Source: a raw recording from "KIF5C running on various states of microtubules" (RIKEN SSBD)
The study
Cell-free experiments on how binding of kinesin-1 (KIF5C) affects the lattice spacing of GDP microtubules. The project also holds four fluorescence clips of one field around a motor washout; this is its only X-ray movie.

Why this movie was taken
To follow oriented GDP microtubules given a mutant motor and then a nucleotide analogue. K11C is KIF5C with its L11-alpha4 junction replaced by that of KIF1A (18.7 µM, 20% of tubulin), added after frame 1; 1 mM AMPPNP was added after frame 16 (exact times unknown). These are fibre diffraction patterns (SPring-8 BL45XU) averaging many microtubules, not real-space pictures. Beam at centre; meridian (microtubule axis) near vertical, equator near horizontal. Farther out means a shorter repeat: about 0.0017 nm^-1 per pixel (inferred), so 4 nm falls about 145 pixels above and below centre, 8 nm at half that. Exposures 30 s (archive lists 15 s): frame 1 at 0 s, 7-16 at 190-460 s, 21-30 at 617-887 s; 2-6 and 17-20 are black, unrecorded. Bars, specks and central disc are detector gaps, bad pixels and beam stop. Grey is relative to each frame's radial background, so uniform rings and absolute intensity are suppressed; smoothed, fixed contrast.

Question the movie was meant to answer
Do the position, strength or sharpness of the microtubule reflections change after K11C and after AMPPNP, and if so, where in the pattern and when?

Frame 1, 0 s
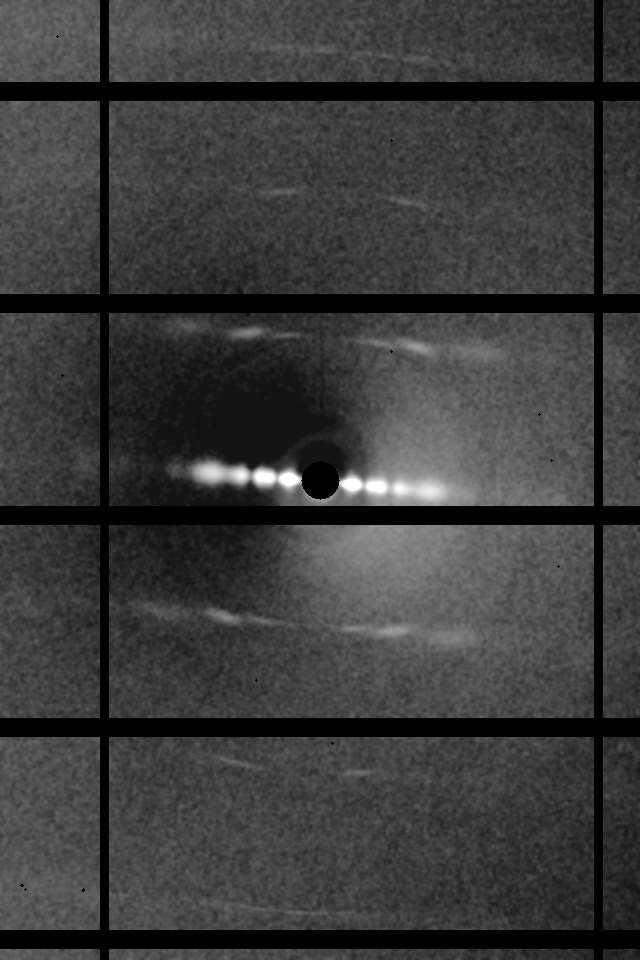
Microtubules are hollow tubes of αβ-tubulin, built from parallel protofilaments in which monomers repeat about every 4 nm and dimers about every 8 nm. After GTP hydrolysis, the GDP lattice is generally compacted along its axis. Kinesin-1 binds once per dimer, and other work indicates that its strong binding can stretch the GDP lattice by a percent or so. K11C carries KIF1A's L11-α4 junction, near the microtubule-binding face, so it probably tests whether that junction matters for lattice control. AMPPNP, a slowly hydrolysed ATP analogue, should favour strong binding.

Here, before motor is added, the microtubules are intact and well aligned. Along the equator, a series of intense maxima fits the fringes of a hollow cylinder about 22-23 nm in mean diameter, with the outermost strong peak, near 0.2 nm⁻¹, probably from the protofilaments around the wall. Tubulin's monomer repeat gives narrow layer lines at about 4, 2 and 1.3 nm; the 4-nm peaks lie either side of the meridian, as a helical lattice requires. No clear 8-nm line appears, as expected when α- and β-tubulin look alike and no motor marks each dimer. Kinesin decoration could add that line; axial expansion would draw the layer lines inward, most measurably the outer ones.

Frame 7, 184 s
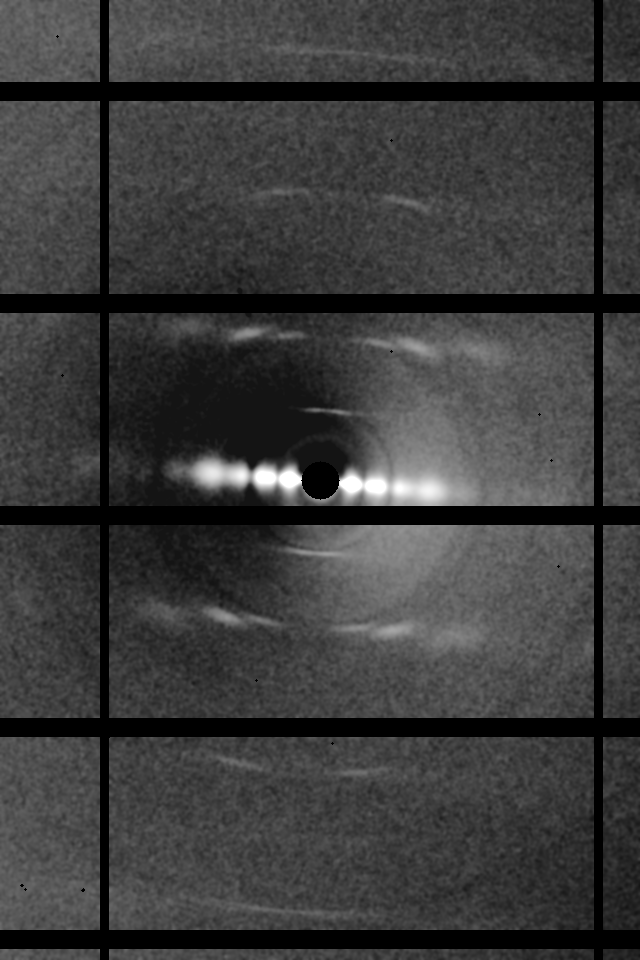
K11C is now bound to the microtubules at regular 8-nm intervals, probably one motor domain per occupied αβ-dimer. A narrow 8-nm line, absent before, crosses the meridian on both sides of the beam. Because motors mark only one site per dimer, even partial decoration (at most about a fifth of dimers, if each motor takes one) reveals the dimer repeat that α/β similarity hid. Sitting outside the wall, they should draw this line closer to the meridian than tubulin's own 4-nm peaks. Binding occurred before AMPPNP, within the unrecorded gap, so its speed is unknown.

The tubulin lattice shows no clear axial stretch. The 4-, 2- and outer 1.3-nm lines stay essentially in place, although a 1% expansion should shift the outermost by several pixels; smaller changes remain possible. Broader equatorial maxima and longer 2-nm arcs suggest slightly poorer alignment, probably from mixing in the motor. The thin dark ring at the 8-nm radius is probably background subtraction.

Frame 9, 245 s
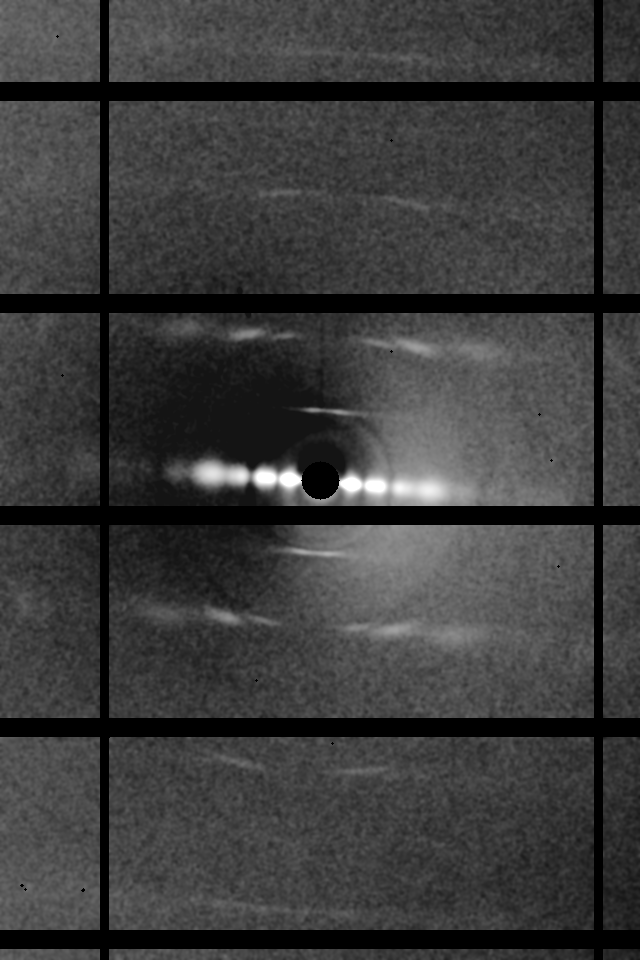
K11C is still accumulating on the microtubules, or becoming better ordered there, before AMPPNP is added: its 8-nm line brightens by about 30% over background in one minute and stays narrow. Binding was therefore not at equilibrium when recording resumed, although individual heads may also be detaching and rebinding, which the average over many microtubules would hide.

The tubulin lattice is starting to lengthen along its axis. The 8-, 4-, 2- and 1.3-nm lines all edge inward by about 0.2%, near the limit of what can be measured, but in the same direction in every line. Stretching would fit motors without nucleotide, which in other work expand the GDP lattice (PMC12186500). The microtubules also realign after the disturbance of adding motor, since the equatorial and 4-nm peaks narrow around the axis.

The 2- and 1.3-nm lines grow fainter while the hollow-wall fringes persist. This suggests growing irregularity in subunit position, perhaps from uneven stretching, bound motor or X-ray damage.

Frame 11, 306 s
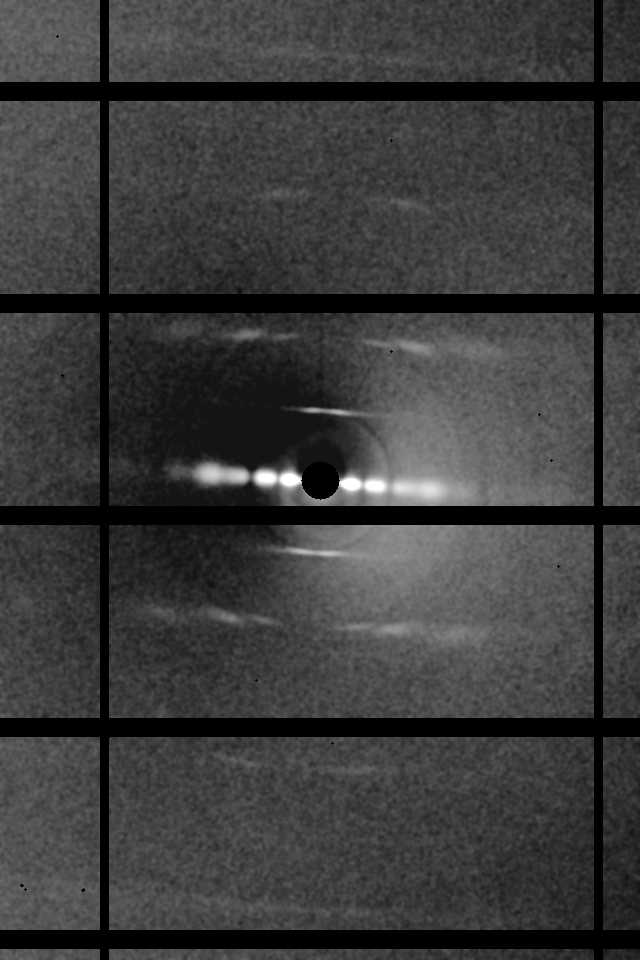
The tubulin lattice is stretching along its axis while K11C decoration strengthens, before any AMPPNP. All the axial lines, from 8 to 1.3 nm, have moved inward by about 0.6% since 184 s, lengthening each dimer by roughly 0.05 nm. The motor's 8-nm line brightens by about another quarter in this minute. Kinesin-1 binds selectively to expanded lattices and, without nucleotide, expands them (PMC12186500), so stretch and binding may be reinforcing each other; a stretched lattice could also strengthen the 8-nm line by making α- and β-tubulin less alike.

Tubulin's 4-nm peaks now dim along with the 2- and 1.3-nm lines. A simple loss of microtubules from the beam should weaken the 8-nm line too, so subunit order is probably falling, through X-ray damage, uneven stretching or both.

The hollow wall persists, but its cross-section is changing. The dip between the outer two equatorial maxima fills as a shoulder grows beside the inner one, while the outermost stays put. Motor mass added outside the wall could do this. The fixed outermost peak also shows that the axial shift is not a change of scale in the whole pattern.

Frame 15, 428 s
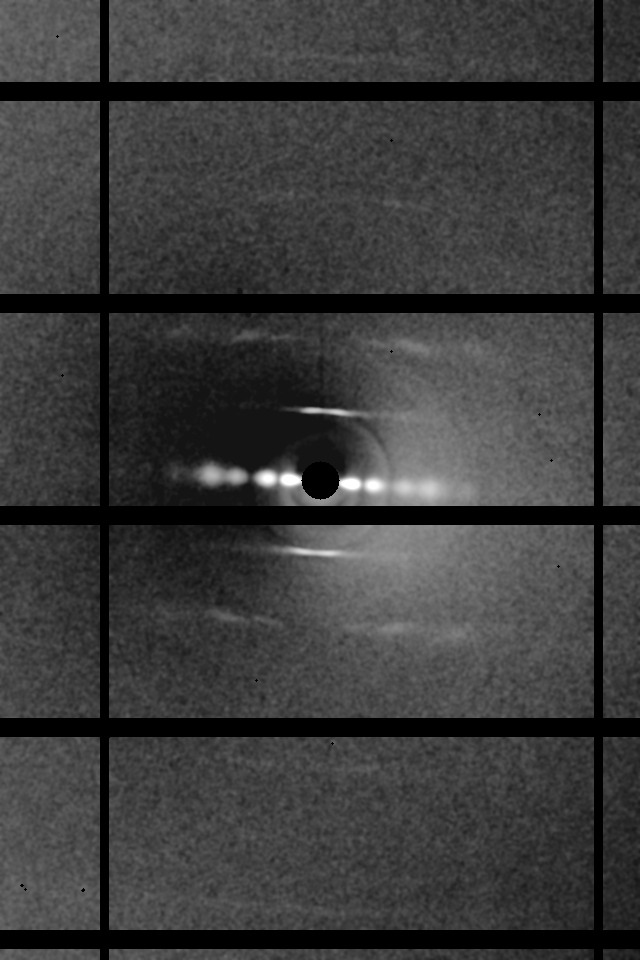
The microtubule lattice completes its axial stretch and levels off, still before AMPPNP. All the axial lines now lie about 0.9% closer to the beam than at 184 s, so the mean dimer has lengthened by roughly 0.07 nm; the well-defined 8-nm spacing stops changing from about 370 s. K11C's 8-nm line brightens by about another third, more slowly toward the end. With motor for at most about a fifth of the dimers if each takes one, a shift of whole lines this large suggests that stretching extends to unoccupied neighbours.

The tubulin lines keep fading: the 4-nm peaks are about half as strong as at 184 s, and the 2-nm line weaker still. X-ray damage, uneven stretching or disorder from bound motor could each blur the finer repeats.

The hollow wall settles into a different equatorial pattern as the stretch completes. The second maximum lies closer to the beam and the third about 6% farther out, while the outermost stays in place, and the dip that had filled reopens as the third maximum reaches its new position. These opposite shifts argue against a simple change of diameter and suggest redistributed radial mass, perhaps motor outside the wall.

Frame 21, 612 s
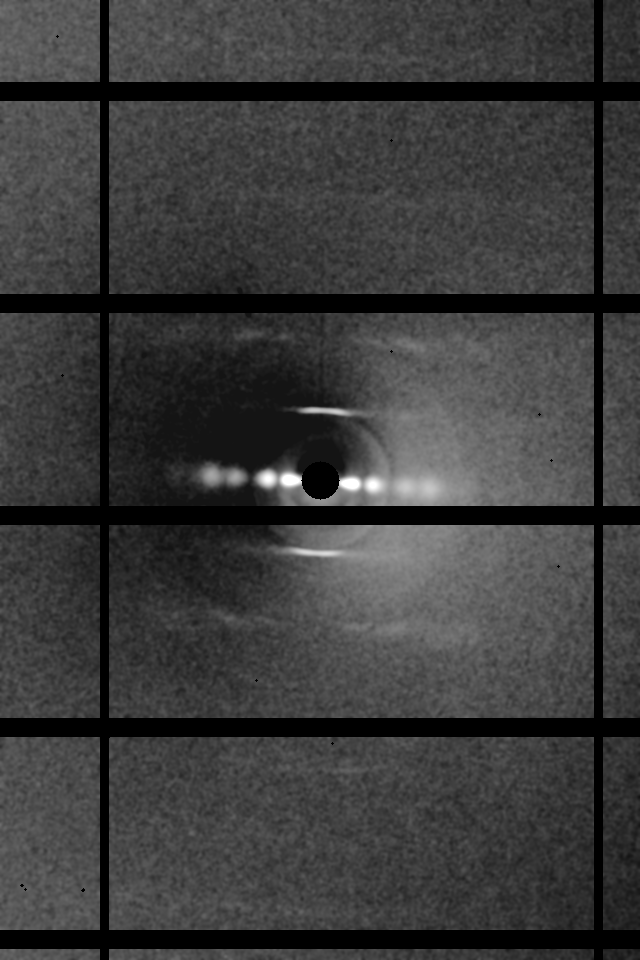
The tubulin lattice partly shortens again by the first exposure after AMPPNP. The axial lines, stretched and steady in the last exposure before the gap, have moved back outward: the sharp 8-nm line recovers about half of its earlier shift, and the noisier 4-nm lines agree. Each dimer loses roughly 0.03-0.04 nm. The reversal fits a change in the bound heads as AMPPNP fills their empty nucleotide sites, but it happened within the unrecorded gap, so its speed is unknown and handling during the addition could contribute.

K11C itself stays bound in register with the dimers. Its 8-nm line is as strong and narrow as before, with slightly shorter flanks, so the shortening did not come from wholesale release of motor. AMPPNP seems to have changed what the bound motor does to the lattice rather than whether it binds.

The hollow wall keeps the equatorial pattern reached before the gap, and tubulin's lines remain faint or dim a little further. Lost order therefore did not recover when spacing did, which makes X-ray damage alone a poor explanation for the earlier stretch.

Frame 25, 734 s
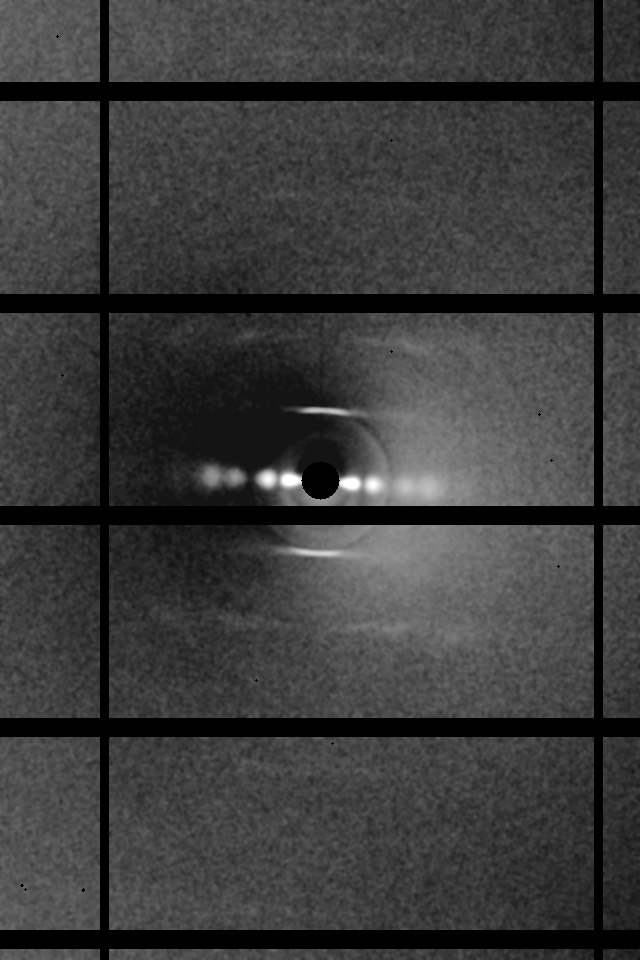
K11C stays bound in register with the tubulin dimers while the partly shortened lattice holds almost steady over two more minutes with AMPPNP. The 8-nm spacing creeps back by only another 0.1% or so, leaving the microtubules about 0.2-0.4% longer than when K11C first appeared. The shortening was therefore nearly finished by the first exposure after the addition. The motor's 8-nm line keeps its narrow width and loses about 5% of its brightness, so there is no large release and no further rise.

The residual stretch may mean that some heads still hold the lattice open, or that a loaded head expands it less than an empty one. The 4-nm lines agree that some stretch remains, but the finer lines are too near the noise to fix its size.

The hollow-wall fringes keep the pattern set before AMPPNP, so radial structure did not return with the axial spacing. The 4-nm peaks and outer equatorial maxima dim slightly, as expected if X-ray damage continues.

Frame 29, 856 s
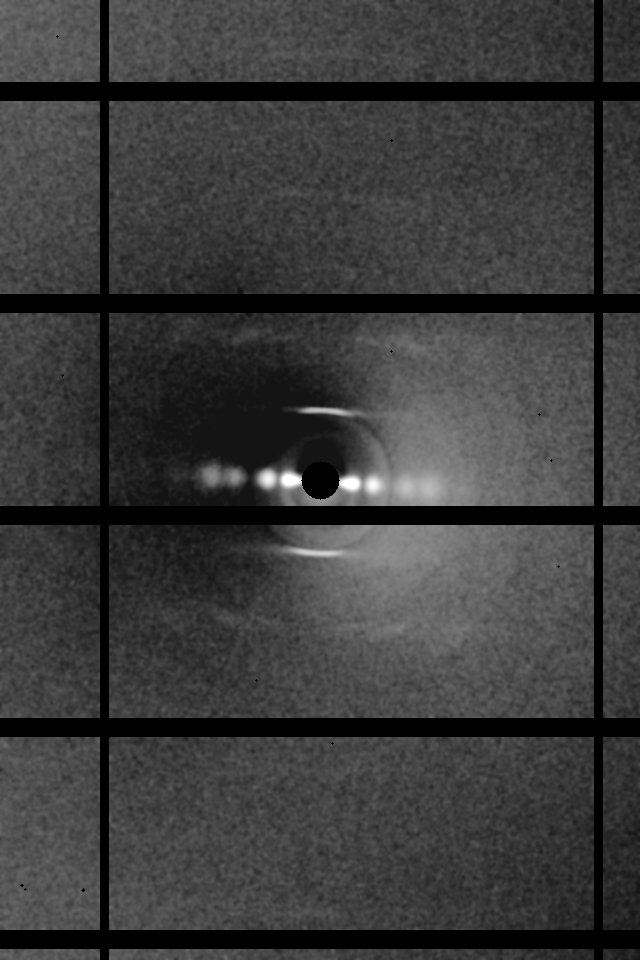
K11C remains bound in register with the tubulin dimers about four minutes after the first exposure with AMPPNP, and the lattice holds its intermediate length. The motor's 8-nm line keeps its narrow width and position, at most slightly dimmer, so there is no large release or added binding. Its spacing stays about 0.2-0.4% longer than when K11C first appeared, neither stretching again nor returning fully.

That stability under continued exposure helps interpret the earlier stretch: the same number of exposures before AMPPNP lengthened the lattice by nearly 1%, whereas now they do not. Stretching therefore follows the state of the motor better than the X-ray dose.

Tubulin's 4-nm peaks continue to fade into broken, noisy patches, and the outer equatorial maxima soften a little more in place. This gradual loss still fits radiation damage to subunit order while the tubes and their bound motors persist. The mutant evidently retains some power to expand GDP microtubules despite its KIF1A junction, but without wild-type KIF5C the movie cannot say whether that power is reduced.

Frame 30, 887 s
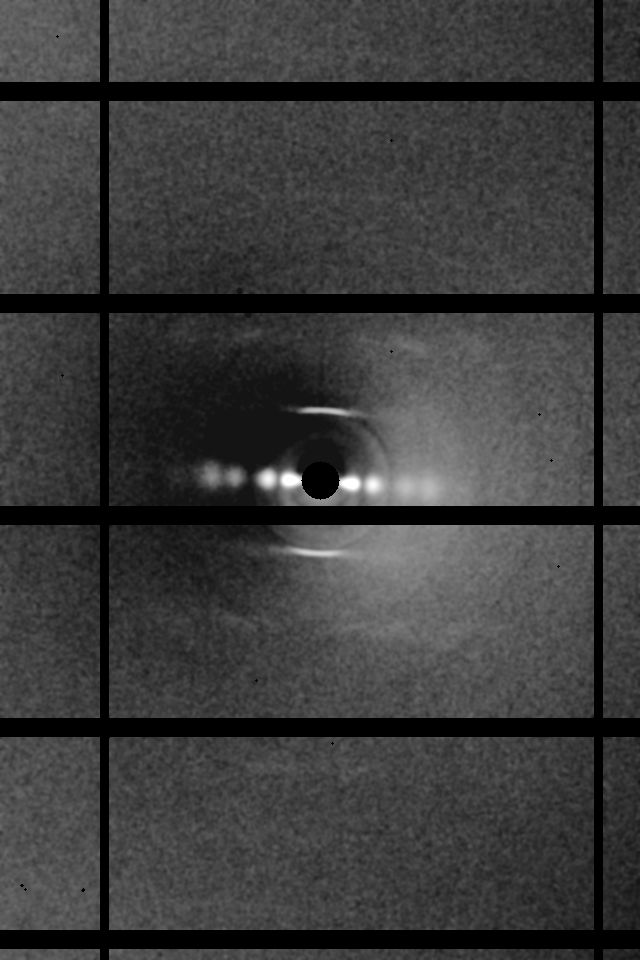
K11C stays bound in register with the tubulin dimers in this last exposure, and the system does not visibly change over these 30 s. The motor's 8-nm line holds its position, narrow width and approximate strength, so the possible slight dimming noted before has not become a progressive release of motor.

Tubulin's 4-nm peaks remain faint, broken patches, and only a trace of the 2-nm line hovers near the noise. The hollow-wall fringes also stay in place, so tubes still lie aligned even though their fine subunit order has largely faded.

Across the movie, the microtubules respond in two phases. K11C binds and, over several minutes without AMPPNP, the lattice lengthens by nearly 1% as decoration strengthens; once AMPPNP is present, roughly half or more of that stretch is gone although the motor stays bound. The fading of tubulin's lines runs through both phases and probably reflects radiation damage in part. The KIF1A junction does not abolish lattice expansion here; whether it weakens it depends on comparison with wild-type KIF5C at the same low occupancy.

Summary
Microtubules are tubulin tubes with a monomer repeat of about 4 nm. Kinesin generally binds once per 8-nm dimer, and kinesin-1 without nucleotide is reported to expand the GDP lattice (PMC12186500). At 0 s, well-aligned microtubules gave hollow-wall fringes on the equator and lines at 4, 2 and 1.3 nm, without a clear 8-nm line. By 184 s, K11C had bound in register with the dimers, drawing a sharp 8-nm line while the lattice had hardly lengthened. Between 184 and 428 s the motor line more than doubled in brightness over background, and all axial lines moved inward by about 0.9%: the lattice stretched, levelling off from about 370 s. By 612 s, after AMPPNP, about half of this stretch had reversed, although the motor line stayed equally strong. Spacing then held nearly steady to 887 s. Tubulin's lines faded from 184 s onward, probably in part through X-ray damage, while the tubes and bound motors persisted.

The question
Yes, in position and strength. After K11C, an 8-nm line appears between 0 and 184 s and brightens until about 460 s. The 8-, 4-, 2- and 1.3-nm lines shift inward together, by about 0.2% at 245 s, 0.6% at 306 s and 0.9% by 428 s, relative to 184 s. The outermost equatorial maximum stays in place, so the whole pattern was not rescaled.

After AMPPNP, the axial lines move back outward within the 459-612 s gap. The 8-nm spacing is then about 0.2-0.4% above its 184-s value and the 4-nm spacing about 0.4-0.5%; the finer lines are too faint to decide. The motor line loses only about 5% of its strength and keeps its width. Tubulin's lines fade throughout. Unrecorded gaps hide the speed of binding and of the reversal. K11C can still expand the lattice, but without wild-type KIF5C any weakening by its junction stays unresolved.

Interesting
1. Stretch and motor line grow together over four minutes, although K11C could fill only about a fifth of the dimers if each motor takes one. Expansion may spread to unoccupied neighbours and favour further binding. The joint rise is clear; cooperation is a guess, since a stretched lattice can itself add 8-nm intensity (PMC10049219). Test: raw integrated intensities with motor titration.

2. AMPPNP partly reverses the stretch without releasing the motor, so the bound head's nucleotide state may set lattice length. The reversal is clear in the 8-nm line and supported by the 4-nm lines; its cause is less certain because of the gap. Test: buffer without AMPPNP, motor-free exposures, and wild-type KIF5C.

3. On the equator, the second maximum moves inward and the third outward by about 6%, mostly between 245 and 398 s, and neither returns after AMPPNP. Opposite shifts argue against simple diameter change and suggest mass outside the wall, perhaps bound motor. Sure of the third's shift, less of the second's, which was saturated. Test: unsaturated profiles fitted with decorated-wall models, plus cryo-EM.

